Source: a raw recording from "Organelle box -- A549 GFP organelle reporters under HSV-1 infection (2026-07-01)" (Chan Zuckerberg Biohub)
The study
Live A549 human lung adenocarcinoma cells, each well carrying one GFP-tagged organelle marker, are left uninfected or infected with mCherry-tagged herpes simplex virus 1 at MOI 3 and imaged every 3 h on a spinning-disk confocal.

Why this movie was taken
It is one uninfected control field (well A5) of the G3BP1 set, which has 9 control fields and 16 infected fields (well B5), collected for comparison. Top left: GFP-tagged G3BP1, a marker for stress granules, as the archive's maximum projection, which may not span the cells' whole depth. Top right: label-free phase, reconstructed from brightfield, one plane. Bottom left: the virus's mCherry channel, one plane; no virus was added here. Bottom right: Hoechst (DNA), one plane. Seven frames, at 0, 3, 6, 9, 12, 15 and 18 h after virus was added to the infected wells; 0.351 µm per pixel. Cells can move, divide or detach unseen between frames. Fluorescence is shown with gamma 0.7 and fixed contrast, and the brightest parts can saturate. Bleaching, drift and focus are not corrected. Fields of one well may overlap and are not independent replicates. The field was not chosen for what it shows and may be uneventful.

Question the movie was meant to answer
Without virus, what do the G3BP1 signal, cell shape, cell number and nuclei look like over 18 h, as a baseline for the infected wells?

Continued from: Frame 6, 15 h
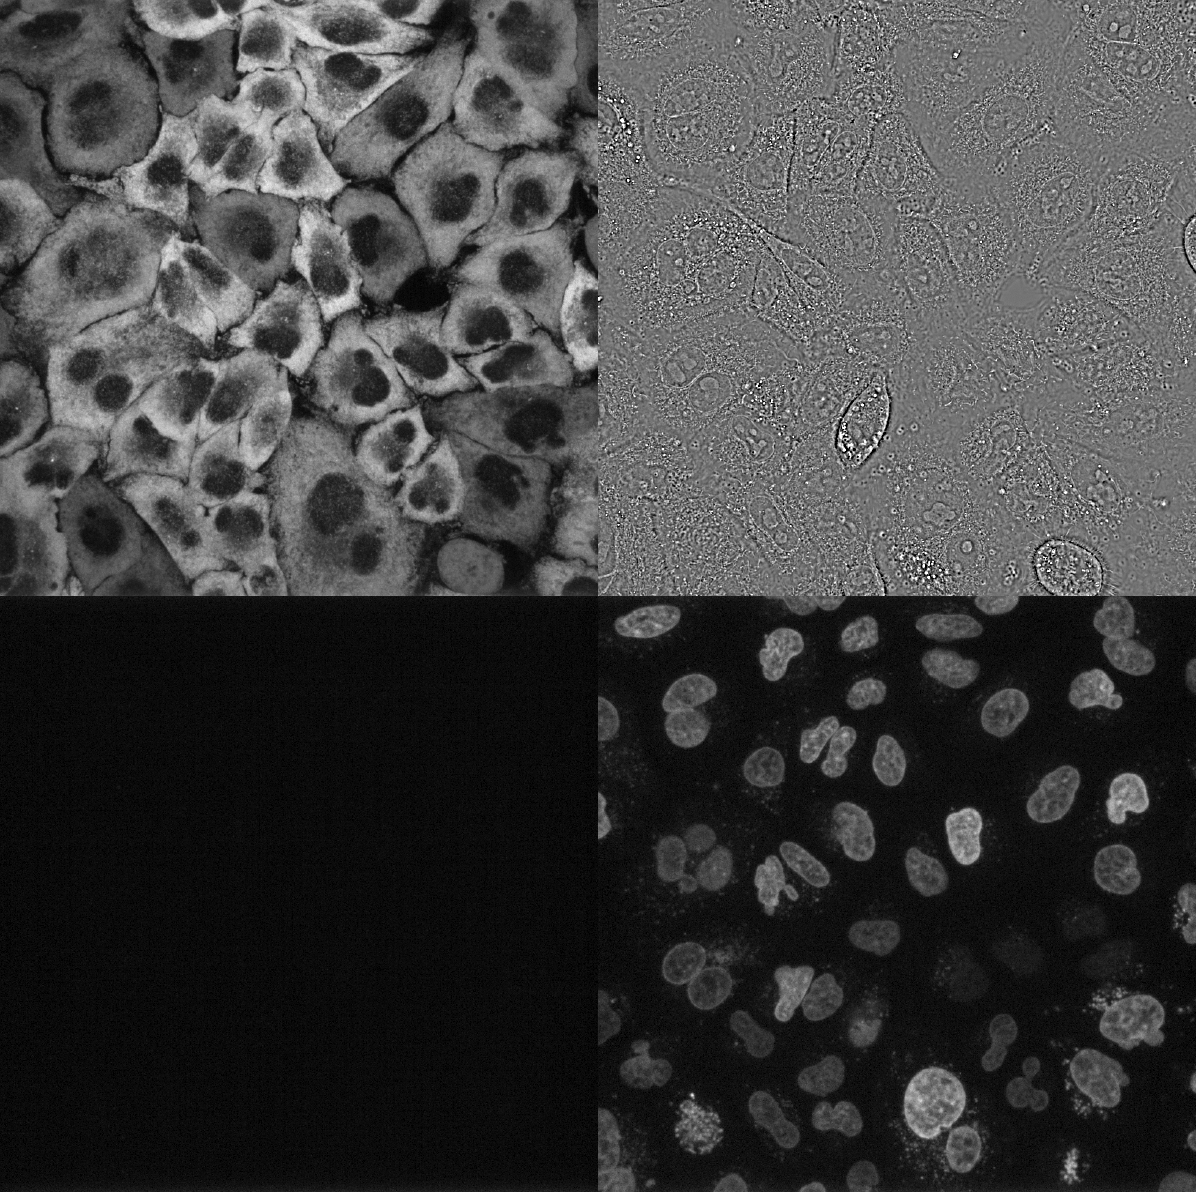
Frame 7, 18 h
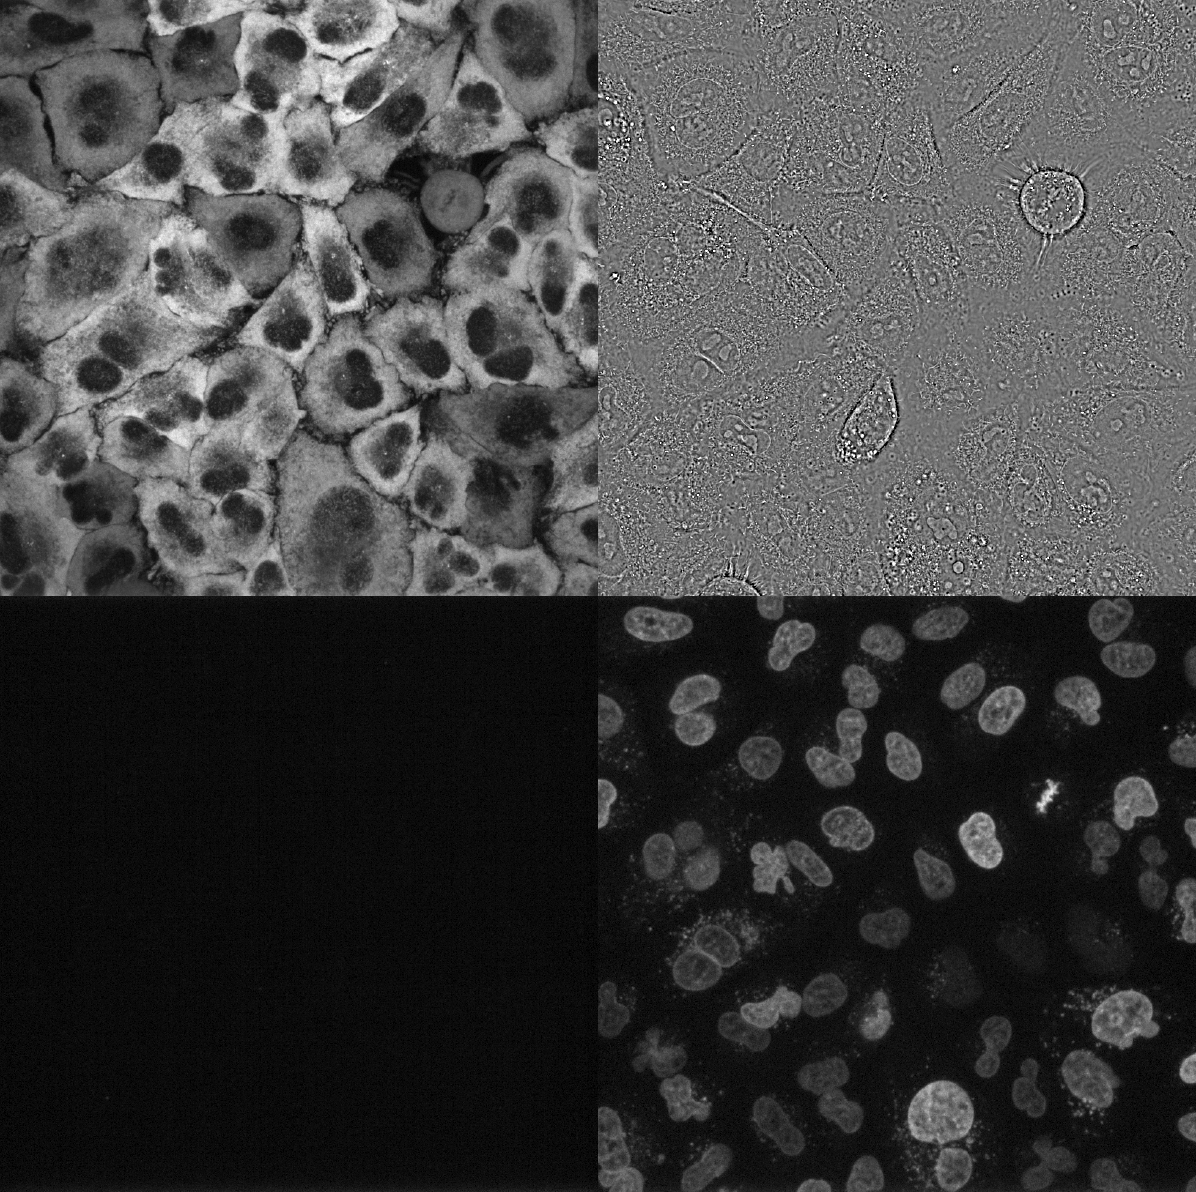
The uninfected cells are still dividing as the layer nears confluence, covering over 90% of the field. The upper-right cell that was spread at 15 h has rounded into metaphase, with a compact chromosome plate, G3BP1 throughout and retraction fibres marking its former footprint. Its rounding temporarily exposes space, while the central gap has closed. Another cell, cut by the bottom edge, has also rounded with retraction fibres.

Both mitotic cells of 15 h have probably divided: the prophase cell at lower left and the metaphase cell at lower right have each been replaced by two spread cells with lobed nuclei that exclude G3BP1. Just below the metaphase cell's right-hand neighbour, one cell has probably become two smaller ones with small nuclei, its mitosis unseen between frames.

Not every separation lasts. The dim pair right of centre, divided by a clear gap at 15 h, is now one outline holding two nuclei. The two stacked cells at upper middle, probably born since 12 h, have likewise lost their dark border, and so has the pair of narrow-nucleus cells just below, whose parentage is less clear. Late regression of cytokinesis would explain this and make binucleate cells, although overlap in the crowded projection could hide a border.

G3BP1 remains dispersed with sparse foci. Through 18 h, this baseline is proliferation and gap closure without visible stress-granule assembly.

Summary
G3BP1 is a cytoplasmic RNA-binding protein that condenses into stress granules when stalled translation exposes mRNA. In these uninfected cells it stayed dispersed while they moved, divided and closed the layer. Cells covered a little over half the field at 0 h, about three quarters by 6 h and over 90% by 18 h, when the main opening surrounded a rounded mitotic cell.

A cell at the right edge was probably mitotic at 0 h, and a tapered cell had probably divided by 3 h. Mitosis was caught directly at 9 h (metaphase plates and a probable anaphase), 12 h (late prophase, metaphase, probable telophase), 15 h (prophase and metaphase) and 18 h (metaphase), with rounded cells also cut by the field's edges at 15 and 18 h. Several more cells probably divided between frames, notably at the upper right by 12 h and upper middle by 15 h. Most mitotic cells were later replaced by pairs of spread cells. G3BP1 was excluded from nuclei in interphase and prophase, pervaded metaphase cells, and was excluded again in daughters, as expected from envelope breakdown and reassembly. One small cell that was blebbed at 0 h smoothed, spread and persisted throughout.

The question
The movie answers this clearly for one field, but only partly as a general baseline. Without virus, G3BP1 remained cytoplasmic with sparse foci in every frame, at levels that varied between cells but with no overall rise or fall. Cells changed from separate, often tapered shapes (0 h) to a nearly continuous polygonal layer (15 and 18 h), rounding for mitosis. Visible nuclei roughly doubled, from just over 30 to about 60 or slightly more, through division plus cells entering the field; two other control fields of this well rose about 1.5- to 1.7-fold. Nuclei were often lobed or multiple from the start. Hoechst signal fell by about 40% over 18 h, even in the giant nucleus that did not divide, so dye loss or bleaching must be allowed for before dimming is blamed on virus. No convincing death was seen, and mCherry stayed empty. Small granules or those outside the projection could be missed. This field has no stressed positive control, but one infected field of the set showed clear multiple G3BP1 granules from 9 h, so granules of that size would be visible here.

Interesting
1. Weak Hoechst staining persisted for 18 h in cells right of centre and was passed to their apparent daughters at 9 and 15 h. They may share efficient dye efflux, perhaps through ABCG2; about 6% of A549 cells form a verapamil-sensitive low-Hoechst population rich in ABCG2 (PMC6000669). Nuclear depth could contribute. Confidence is moderate. Test with z-stacks, an ABCG2 inhibitor and DNA staining after fixation.

2. Three pairs of cells with borders at 15 h had none visible at 18 h. In another control field, a giant cell rounded at 12 h, formed three bordered cells at 15 h and was a single multinucleate cell at 18 h. This favours cytokinesis regressing late, as reported in human hepatocyte organoids (PMC11090133), and would explain the many multinucleate cells. Confidence is moderate for the dim pair and low for the others, because cells can overlap. The giant and trinucleate cells here remained without evident division, but the other field shows that such cells can still enter mitosis, so lasting arrest is unproven. Test with a membrane marker, minute-scale imaging and a cell-cycle reporter.

3. Isolated G3BP1 foci occurred without a general granule response. The brightest were at 0 h and had mostly gone by 3 h, here and in two other controls, perhaps a brief effect of handling; fainter foci were fewest around 12 h and more frequent again by 18 h. They could be small stress granules, aggregates or overlap with other structures, and might inflate counts in infected wells, especially at 0 h. Their presence is fairly certain, their identity is not. Test with TIA1, eIF4G and P-body staining, plus arsenite and cycloheximide.

